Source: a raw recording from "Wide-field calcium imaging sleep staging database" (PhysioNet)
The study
A collection of GCaMP recordings from 12 mice at 16.81 Hz, each 10 s epoch scored by the authors as wake, NREM, REM or artefact. As its name says, it is a sleep-staging database, pairing cortical calcium imaging with state scores.

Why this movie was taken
It is one minute of one recording among many, picked to hold a change of scored state if there was one, not for what it shows; it may be uneventful. Live widefield GCaMP imaging of the whole dorsal cortex, as processed by the authors; single cells are not resolved. The front of the brain appears to be up. Mid-grey is baseline, white +2.6%, black -2.6%; outside the brain is also black. The authors' scores for successive 10 s epochs: awake, awake, awake, NREM, NREM, NREM. No stimulus is stated. 504 frames cover 0 to 60 s (about 0.12 s each), each the mean of 2 and enlarged 4-fold. Scale not recorded. The whole-brain mean appears to have been removed, so shared slow waves are hidden and regions can look opposed. One contrast is used throughout, set for this movie alone, so brightness cannot be compared directly between movies.

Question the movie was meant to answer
How is calcium signal distributed over the dorsal cortex from moment to moment, and does its pattern or timing differ between epochs scored differently?

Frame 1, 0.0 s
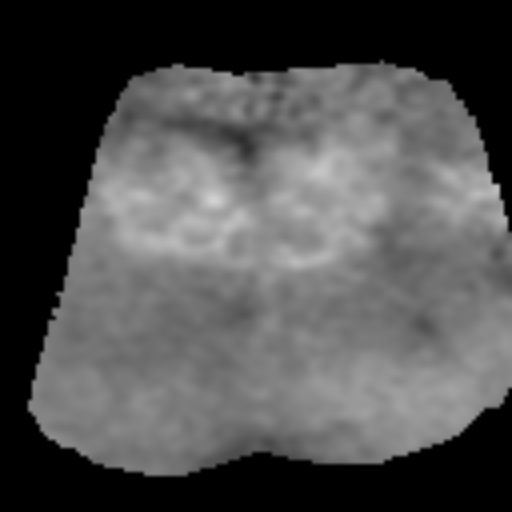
The dorsal cortex of a mouse is being filmed through GCaMP, which brightens when spiking and synaptic input raise calcium. Each point pools many cell bodies, dendrites and axons, probably mostly in the upper layers. Frontal and secondary motor areas lie at the front, primary motor and somatosensory cortex behind and lateral, retrosplenial cortex along the rear midline, visual cortex at the back. Callosal fibres and shared thalamic input normally link matching areas of the two hemispheres. In waking, acetylcholine and noradrenaline keep cortical neurons depolarised and activity desynchronised; in NREM these fall, and neurons alternate between active and silent periods as slow waves. The recording tests whether regional patterns change as the scored state passes from awake to NREM.

In this first, awake-scored epoch, both hemispheres carry relatively high calcium in a patchy band across probable motor and medial sensorimotor cortex, with a further patch in the right lateral, probably somatosensory, cortex. Retrosplenial and visual areas sit near baseline. This could reflect movement or whisking, but no behaviour is shown. With the whole-brain mean removed, the band is high only relative to the rest. The narrow low streak ahead of it on the left probably follows a vessel, so blood volume or motion may contribute.

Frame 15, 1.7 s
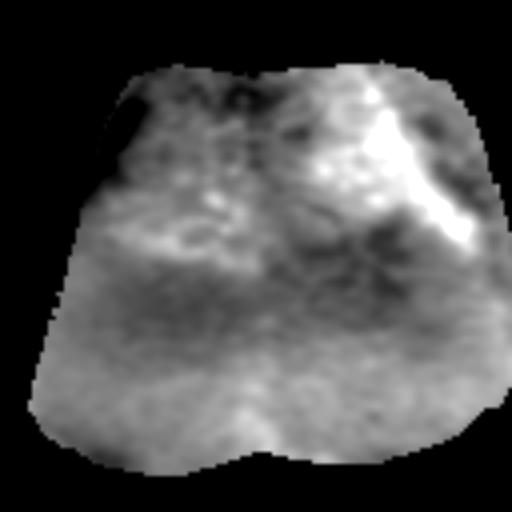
The mouse probably moves at about 1.4 s, still within the awake-scored epoch, and sensorimotor cortex fires up again on both sides. Until then the bilateral band holds for about 0.7 s, then fades toward baseline by 1.1 s, as expected if a brief burst were subsiding. At 1.5 s it returns at 0.7 to 0.8% in both hemispheres, while medial parietal cortex drops on both sides, to about -1% on the left and -0.8% on the right by 1.7 s. Matched change in callosally linked areas within about 0.2 s is the best evidence here for real neuronal activity, though mean removal may deepen the parietal low.

A second, opposed change is laid over it. The right frontolateral cortex climbs to saturation while the left anterolateral edge falls to the bottom of the range, and by 1.7 s the left band is fading again. The brightest strip is straight and sharp-edged, crossing probable area borders, and branching lows like vessels lie behind it. Brain displacement or altered lighting probably explains this part better than neurons being driven or silenced.

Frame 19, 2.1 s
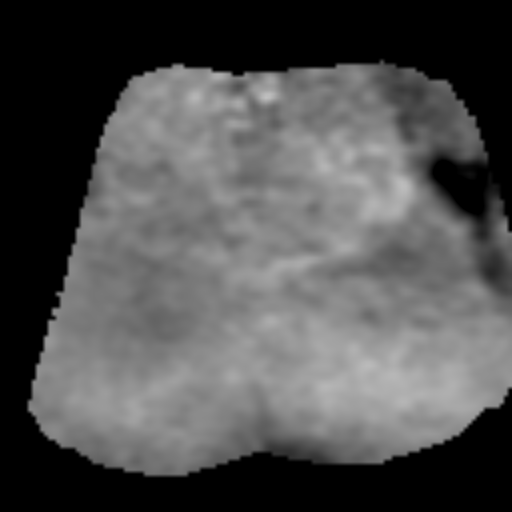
The sensorimotor cortex returns toward baseline within about 0.4 s, as though the probable movement were ending. The left sensorimotor band is mostly gone by 1.8 s, and the paired parietal low lifts with it. The right motor patch declines more gradually through 2.0 s and leaves a weak, mottled remnant, a course compatible with neurons firing less while GCaMP releases its calcium.

The margins behave differently. The left anterolateral low recovers about half its depth within about 0.1 s and most of it within about 0.4 s, while a sharp-edged low deepens at the right lateral margin from 1.9 s, just outside the fading strip. The rear midline, where the large venous sinuses meet, also switches from high to low. Such edge and vessel reversals strengthen the case for the brain shifting or settling back, rather than lateral neurons being silenced.

Visual cortex stays mildly above baseline on both sides, more on the right. This may be modest activity or an effect of mean removal; nothing here indicates sleep.

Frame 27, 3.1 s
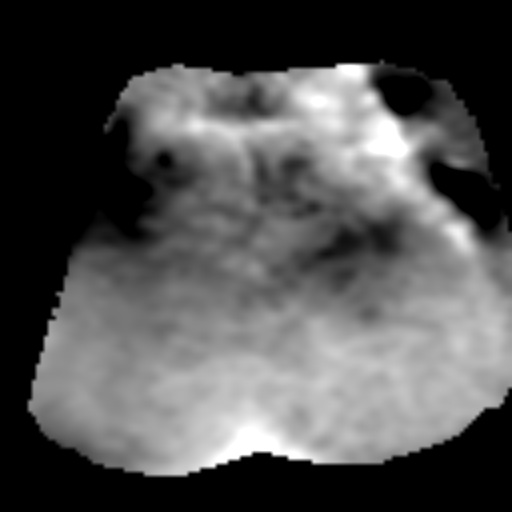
The awake mouse probably starts a second bout of movement, so the quiet at 2.1 s was a pause rather than an end. The brain has not fully settled in between: the right lateral low stays at the bottom of the range and a second one opens at the right frontal corner from 2.3 s. A curved rim along the rear of sensorimotor cortex shows on both sides at 2.4 s, gives way at 2.5 s to a posterior rise that is stronger on the right, and returns at 2.6 to 2.7 s with patchy sensorimotor signal.

That bilateral rise could include motor and returning touch signals, but the rear midline, over the venous sinuses, jumps to nearly +2% in the same 0.1 s step. It therefore begins together with displacement and cannot be taken as firing alone.

By 3.0 to 3.1 s the left lateral margin also falls to the bottom of the range and the right frontolateral strip saturates again. Calcium leaving GCaMP would not normally produce so abrupt and deep a fall. Visual cortex remains diffusely above baseline, more on the right, perhaps through arousal or mean removal.

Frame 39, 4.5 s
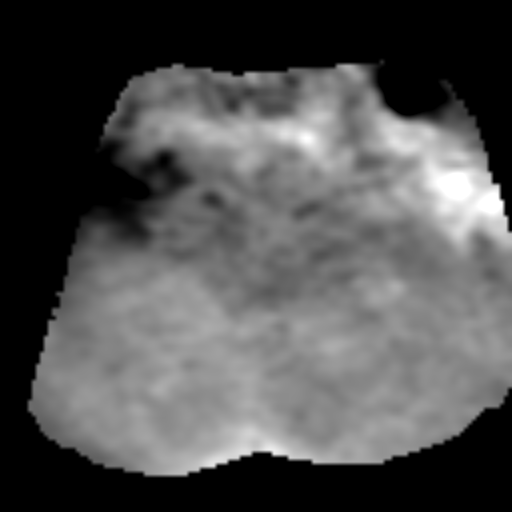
The awake mouse probably stays displaced or keeps moving through this interval, and the right lateral cortex reverses as the brain partly resettles. The deep low at the right margin shrinks from 3.1 to 3.6 s and is gone by 3.8 s, as the straight bright strip beside it breaks up. Nearly the same tissue then rises to near saturation by 4.3 s and holds to 4.5 s. Lateral somatosensory neurons may contribute through touch or whisker input, but the left margin stays at the bottom of the range, shrinking only slightly by 4.5 s, so changing position or lighting remains the likelier main cause.

The bright frontal band, peaking near 3.8 s, is probably not motor cortex firing. It crosses the midline unbroken and lies along the same line as the narrow frontal low seen at 0.0 s and again just before the movement, with its contrast reversed. A large vein or tissue edge, shifted sideways, would do this; motor neurons on either side could still add to it.

Visual cortex and the rear midline drift toward baseline, perhaps partly through mean removal.

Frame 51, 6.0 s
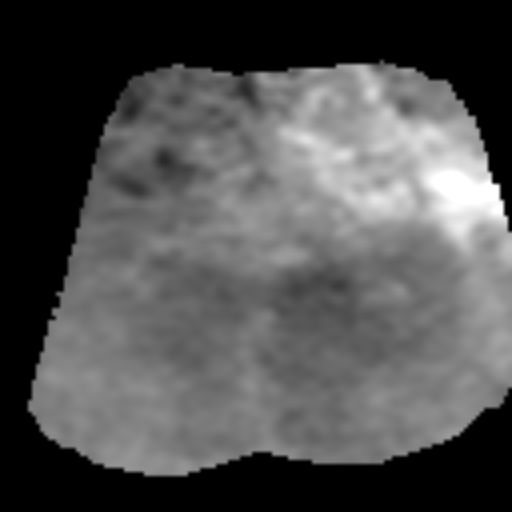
The brain probably settles back during this interval, while right motor and lateral somatosensory cortex stays relatively active in the awake-scored mouse. The deep lows at the left margin and right frontal corner shrink together and are largely gone by 5.5 to 5.7 s, as expected if tissue edges and vessels were returning to place. The right lateral high remains saturated throughout, and mottled signal in right motor cortex strengthens from about 5.2 s as the left half of the frontal band fades. Because this signal outlasts the edge lows, sustained firing is now more plausible than at 4.5 s, perhaps from movement or touch on the left side of the body. Residual displacement or blood volume could still contribute.

Medial parietal and retrosplenial cortex falls modestly on both sides from 5.2 s, more on the right, beside a midline strip, probably the sagittal sinus, that stays near baseline. These neurons may be quieter, but mean removal would also lower them as the edge lows recover.

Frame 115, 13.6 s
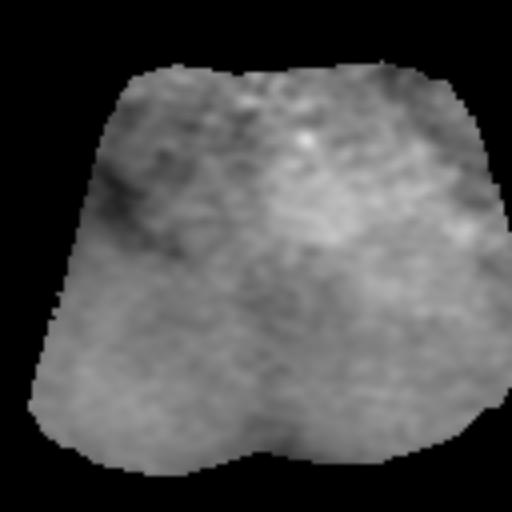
Medial parietal cortex goes relatively quiet on both sides while right motor and neighbouring sensorimotor cortex stays active in the awake-scored mouse. The parietal low becomes a mirrored pair at about 7.6 to 8.1 s, near -1%, lifts by about 10 s, and returns more faintly near 11.5 s. Its bilateral form within one to two seconds fits quieter firing in callosally linked areas, though mean removal could also contribute.

The right sensorimotor high persists through 11.1 s, dips near 12.2 s and has recovered by 13.6 s, at about the same strength as before but smoother and more medial. This could be sustained firing during continued movement or posture, though the left side never matches it, so slow blood-volume change or residual displacement remains possible.

The right lateral high behaves differently: still saturated at 8.5 s, it fades and then drops abruptly near 9.6 s, leaving a remnant with sharp lows along the margin. That pairing points to another brain shift and weakens my 6.0 s case for sustained lateral somatosensory firing. The oblique low at the left margin, sharper at 13.6 s, probably has a similar origin.

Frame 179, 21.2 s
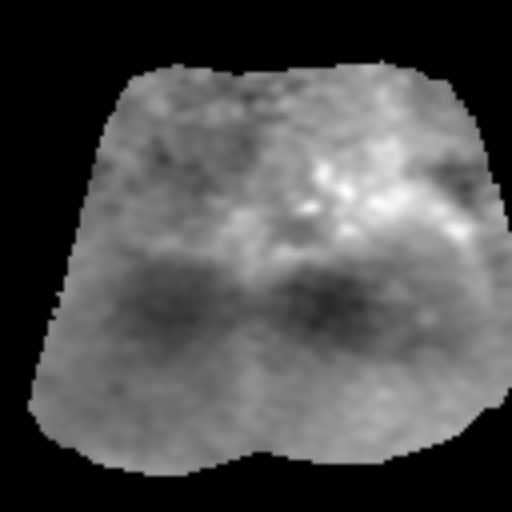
Medial parietal cortex repeatedly becomes less active than the rest of the cortex on both sides, while right motor and sensorimotor cortex stays high in the awake-scored mouse. The paired low near 8 s returns at about 15.3 s, at 18.4 s and, deepest and longest, from 20.4 to 21.2 s, when it reaches -1.2 to -1.5%. Between these bouts the left side recovers nearly to baseline, as at 16.3 and 19.2 s, while the right often keeps a shallow remnant. Their mirrored positions and diffuse borders fit reduced firing in callosally linked association or trunk-hindlimb areas. Uniform mean removal could deepen such lows but would not by itself create discrete pairs.

The right sensorimotor high peaks at 14.9 s, at 1.4%, and again at 18.3 s, close to two of the parietal lows. It later concentrates into an arc of spots, with a weaker left counterpart near the midline at 21.2 s. Repeated spot positions suggest fixed tissue or vessel structure shaping the signal. The sharp right-lateral low appears in sudden steps near 15.4 and 18.5 s and then fades, as expected from continuing small brain shifts. Nothing here specifically indicates sleep.

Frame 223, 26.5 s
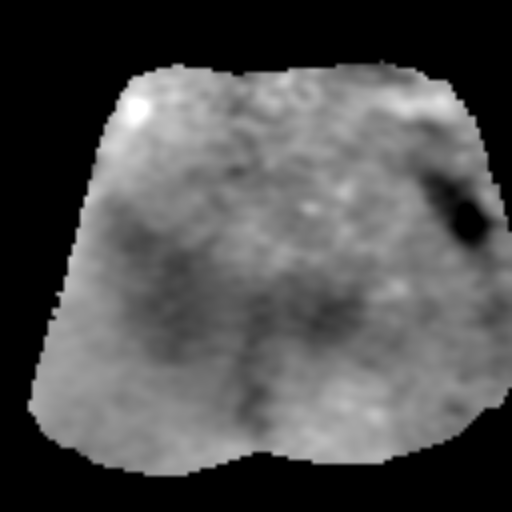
Medial parietal cortex switches between lower and near-baseline activity within about a second in the awake-scored mouse, continuing the recurring pairs of the preceding seconds. The low almost vanishes at 22.1 s, deepens to -1.3 to -1.7% at 23.3 s in nearly the same mirrored territories, has largely gone by 24.2 s, rises slightly above baseline on the left at 25.4 s and is paired again from 26.0 s, broader on the left by 26.5 s. This pace fits changing firing in linked areas better than slow blood-volume change. Such fluctuations also occur in quiet waking, so they do not by themselves indicate sleep.

Sensorimotor cortex surges as the low returns at 26.0 s, by about half a percent on the right and more on the left, then falls to a few spots by 26.5 s while the low persists. The joint onset means mean removal may deepen the low, but the low outlasting the surge shows it is not only a by-product.

An abrupt right-lateral low at 26.0 to 26.4 s, a saturated left frontal corner and a dark rear midline streak, probably along the sagittal sinus, suggest another brain shift that overlaps this last pair and may distort it.

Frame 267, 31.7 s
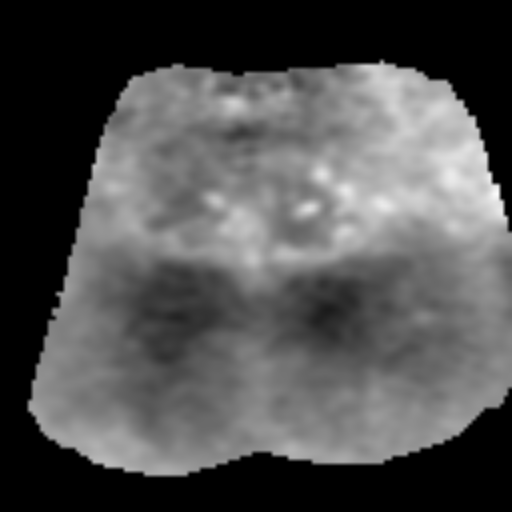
The cortex moves into the first NREM-scored epoch while its front-to-back balance keeps swinging. By about 27.3 s lateral sensorimotor cortex is mildly low on both sides, -0.5 to -0.7%, and the parietal low has nearly gone. The parietal low then rebuilds by 29.1 s, mainly on the right, and weakens at 29.9 s. From 31.1 s it is a deep mirrored pair, still present at 31.7 s with a fairly sharp border against raised sensorimotor cortex and reaching back toward visual cortex on the left.

In other work, falling arousal lets cortical neurons alternate between active and silent periods, so the stronger bilateral contrast could be early sleep. However, its map closely resembles the awake pattern at 21.2 s, so it is not specific to NREM, and one score covers the whole 10 s. Because the frontal rise and parietal fall here deepen together, mean removal may contribute.

The right-lateral low fades, returns abruptly near 29.5 s, before the NREM score begins, and is gone by 30.9 s, as expected from a brief brain shift. Sensorimotor spots recur in familiar places, again suggesting fixed tissue or vessel structure.

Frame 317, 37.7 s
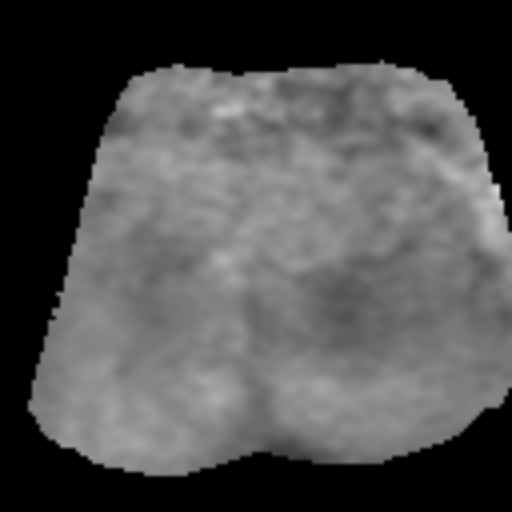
Medial parietal cortex falls quiet on both sides several more times within the first NREM-scored epoch, then recovers almost at once. The paired low weakens by 32.7 s, deepens again from 33.6 to 34.7 s, more on the right, and eases near 35 s. At about 36.2 s the left low reaches back into visual cortex, and at 37.2 s the pair is deep again, -1.1% left and -1.7% right. Within half a second it shrinks to a faint right remnant at 37.7 s.

So fast an end fits neurons leaving a shared silent period, as in early NREM, better than slow blood-volume change. Awake epochs showed similar swings, though, and any brain-wide slow wave has been subtracted, so the near-uniform cortex at 37.7 s need not be a quiet one. Sensorimotor cortex mostly varies opposite to the parietal low, so mean removal may link the two areas.

The sensorimotor spots vanish with the surrounding high, so local tissue probably scales a changing signal. A dark T-shaped frontal line at 32.7 s lies where the bright frontal band lay during early waking, as a vein changing with blood or position would. No edge is driven to the bottom of the range, compatible with less movement.

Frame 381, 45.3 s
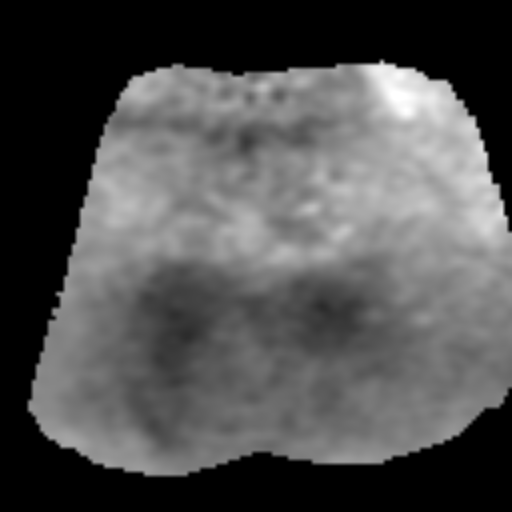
The cortex reverses its front-to-back balance and then settles into a long parietal quiet across the first and second NREM-scored epochs. From 38.1 to 38.6 s medial parietal cortex rises on both sides, to about +1.1% left and +0.7% right, while lateral sensorimotor cortex falls to -0.8 to -0.9% on both sides, about 1.2 s after the deep parietal low at 37.2 s. Visual cortex then falls, most on the right, while parietal cortex is still raised at 39.0 s. Neurons entering and leaving silent periods in turn, as in local slow waves, would look like this.

By 40.2 s medial sensorimotor cortex is high instead. The parietal low rebuilds on both sides together from 40.5 to 41.0 s, eases first on the left by 41.5 s, and is a deep mirrored pair again from 42.2 s. It stays low on average to 45.3 s, though the left weakens near 44.0 s while the right stays deep, so mean removal alone cannot set both.

By 45.3 s the left low extends back toward visual cortex, with medial posterior cortex also reduced. The paired low still resembles waking. The sharp right frontal high and returning dark frontal line probably reflect blood or slight motion.

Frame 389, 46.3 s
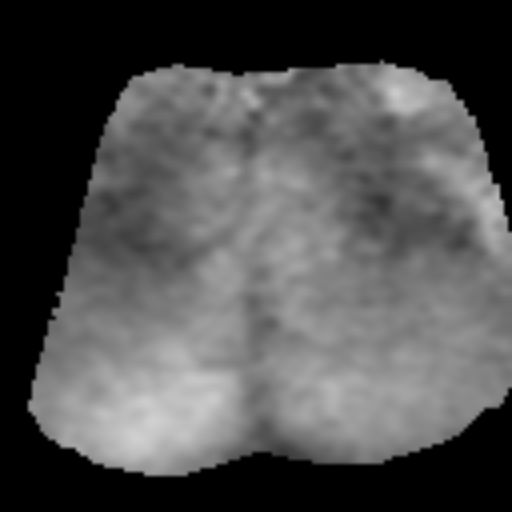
The cortex reverses its front-to-back balance in under a second, within the second NREM-scored epoch, as it did near 38 s. By 45.6 to 45.7 s the paired parietal low has become shallower and spread back into visual cortex, reaching furthest on the right. The left posterior cortex recovers first, from 45.8 s, and the right follows by 46.2 s. By 46.3 s visual and neighbouring medial cortex is raised, most strongly on the left, while lateral sensorimotor cortex has fallen on both sides to about -0.8%, roughly a second after the deepest posterior low.

This could be posterior neurons leaving a silent period as lateral frontal ones enter one, as in local NREM slow waves. The repeat of posterior quiet followed about a second later by lateral sensorimotor quiet makes an ordered process more plausible, but two examples cannot establish a travelling wave. Mean removal may exaggerate the opposition, yet medial sensorimotor cortex stays above baseline, so regional activity probably differs. Diffuse, bilateral borders and this speed argue against blood volume or displacement as the main cause. The dark midline is probably the sagittal sinus, which lacks neurons and stands out as the flanking cortex brightens.

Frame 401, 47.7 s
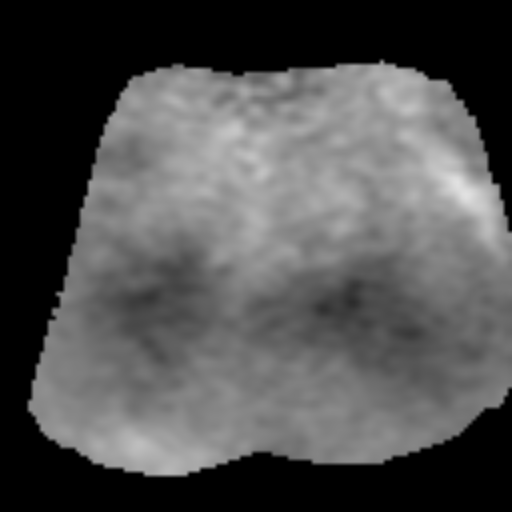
Relative quiet passes from lateral sensorimotor cortex back to parietal cortex in about 1.2 s, within the second NREM-scored epoch. The lateral sensorimotor low holds on both sides at 46.5 s as visual cortex peaks near 46.6 s, about 1.4% on the left and 0.8% on the right. Frontal cortex then recovers as a low builds behind it, first in right lateral parietal cortex, deepest there near 47.0 s, then spreading toward the midline by 47.5 s. The left follows through patchier, separate lows, and by 47.7 s the pair is deep and mirrored while visual cortex fades to a small left posterior remnant.

This fits a silent period moving front to back. In other work, slow waves imaged in mice from anaesthesia toward awakening swept from somatosensory-motor toward visual or retrosplenial cortex, or from visual toward motor cortex (PMC5401891). Subtracting one whole-brain value cannot relocate a low, but local areas falling silent in turn would look similar. The midline streak disappears as visual cortex fades, supporting my sinus reading. The right lateral strip keeps its place while brightening to above 1%, so it probably marks a vessel or edge whose blood or position is changing.

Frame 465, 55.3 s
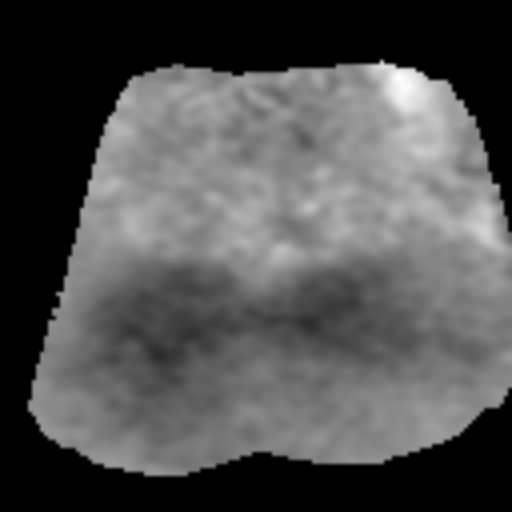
Medial parietal cortex keeps alternating between relative quiet and near-baseline activity as the mouse passes from the second to the third NREM-scored epoch, and its quiet periods lengthen. The pair deepens to -1.5% left and -1.7% right near 48.2 s, then is gone by 49.0 s. After a faint, uneven return at 50.2 s it is mirrored from 50.5 s and holds for over two seconds, deepest on the right near 52.5 s. It nearly lifts at 53.6 s and rebuilds from 54.3 s; by 55.3 s it is broad on both sides and extends further back on the left.

Callosally linked neurons entering silent periods together could produce this. The awake pairs seldom lasted a second, so longer quiet may reflect deepening sleep, but their territories match and blood volume could also sustain a low. The midline between them is reduced less than its flanks, and a dark midline spot at nearly the same place at 49.0 s, when the flanks are near baseline, suggests that a vein contributes; retrosplenial quiet is therefore not established.

The right lateral strip weakens while the frontal corner brightens to saturation, so blood or slight motion is likely there.

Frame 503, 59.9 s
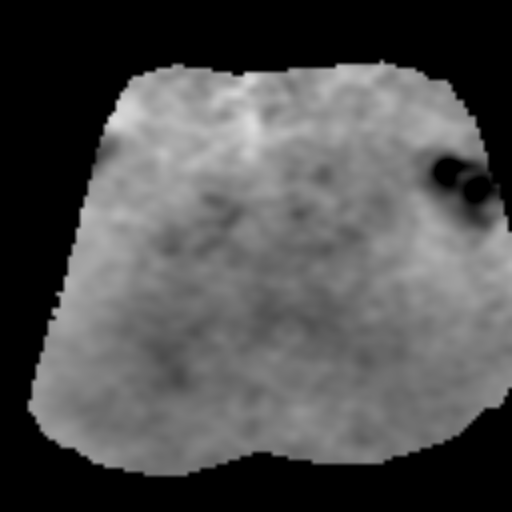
Medial parietal cortex reaches its deepest quiet late in the third NREM-scored epoch, then recovers abruptly as the mouse probably moves. The mirrored low that was already broad at 55.3 s deepens to about -1.6% at 56.1 s, eases by 57.4 s and deepens again, to about -1.6% on both sides at 58.4 s. Linked neurons entering silent periods together remain a good explanation, although sensorimotor spots brighten with both lows, so mean removal or a shared tissue effect may contribute. The midline stays at about -0.7% while its flanks darken, as a sinus without neurons might.

At about 58.5 s the saturated right lateral strip flips to a sharp low within about 0.2 s, the kind of edge reversal seen in early waking. Lateral sensorimotor cortex rises on both sides to about 1% by 58.7 s, a dark frontal vein-like line appears, and the parietal low climbs almost to baseline by 59.3 s. A brief movement with arousal, ending parietal quiet and engaging sensorimotor neurons, would explain this order, but no behaviour is shown and a 10 s score would not resolve it. The right lateral low fades, then returns suddenly from 59.6 s, so a second shift is probable.

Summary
Cortical neurons fire in regional patterns set by thalamic input, callosal links and arousal, and GCaMP reports their pooled calcium relative to the whole-brain mean. In the awake-scored mouse, sensorimotor cortex was raised on both sides at 0.0 s and again at 1.5 s, when medial parietal cortex dropped on both sides. From 1.4 to about 6 s, saturated highs and deep lows at opposite margins (4.5 s) probably reflected movement and brain displacement, mixed with some motor and somatosensory firing. Right sensorimotor cortex then stayed relatively active to about 26 s. The paired parietal low returned near 8, 15, 18, 21, 23 and 26 s, and continued through the NREM-scored epochs, where it became deeper and longer, sometimes reaching visual cortex (36.2, 45.3 s). Near 38.4 and 46.3 s the balance reversed: posterior or parietal cortex rose while lateral sensorimotor cortex fell. At 58.5 s an abrupt edge change, probably movement, was followed by the end of the parietal low.

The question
The movie answers this partly. It shows the distribution well: a front-to-back contrast between sensorimotor and medial parietal cortex, largely bilateral but uneven, plus edge and vessel changes that are probably not neuronal. Within this minute the states differ in degree. Parietal cortex was below -0.8% on both sides for 5, 7 and 20% of the three awake-scored epochs and 27, 39 and 61% of the NREM-scored ones. Its pairs lasted at most about 0.8 s in waking and up to about 2 s in NREM, and right-sided sensorimotor dominance largely disappeared. But the change is gradual rather than a step at 30 s, and it is not specific to sleep: in another recording of this mouse, scored awake throughout, the same pair held for 87 to 88% of the last two epochs, while in a second awake one it was rare. With shared slow waves subtracted, this pattern alone cannot score the state.

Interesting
1. The parietal low recurs from 1.7 s, long before the first NREM score. It could mark quiet waking or drowsiness that 10 s scoring misses; head-fixed mice often fall asleep during imaging (PMC7758068). I am sure of the recurrence, unsure of the meaning. Aligning it to EEG, muscle tone and pupil size across many transitions, with the mean restored, would test this.

2. Twice in NREM, lateral sensorimotor quiet followed a deep posterior low by about a second (37.2 to 38.4 s, 45.5 to 46.5 s), and the second time quiet then passed through right lateral parietal cortex to the parietal pair by 48.2 s. This could be a local slow wave. A weaker version at 26 to 27.4 s in waking was mixed with probable displacement. Confidence is low to moderate from two examples; phase maps over many cycles with simultaneous EEG would show whether the order repeats.

3. The right parietal low is usually deeper, in about 60% of awake and 87% of NREM frames, but the two sides show no consistent lag at about 0.12 s resolution. Strong callosal coupling could explain the shared timing; unequal depth could come from uneven expression, blood or window clarity. Confidence is moderate; haemodynamic correction, a calcium-insensitive fluorophore control and comparison across the mice would help.

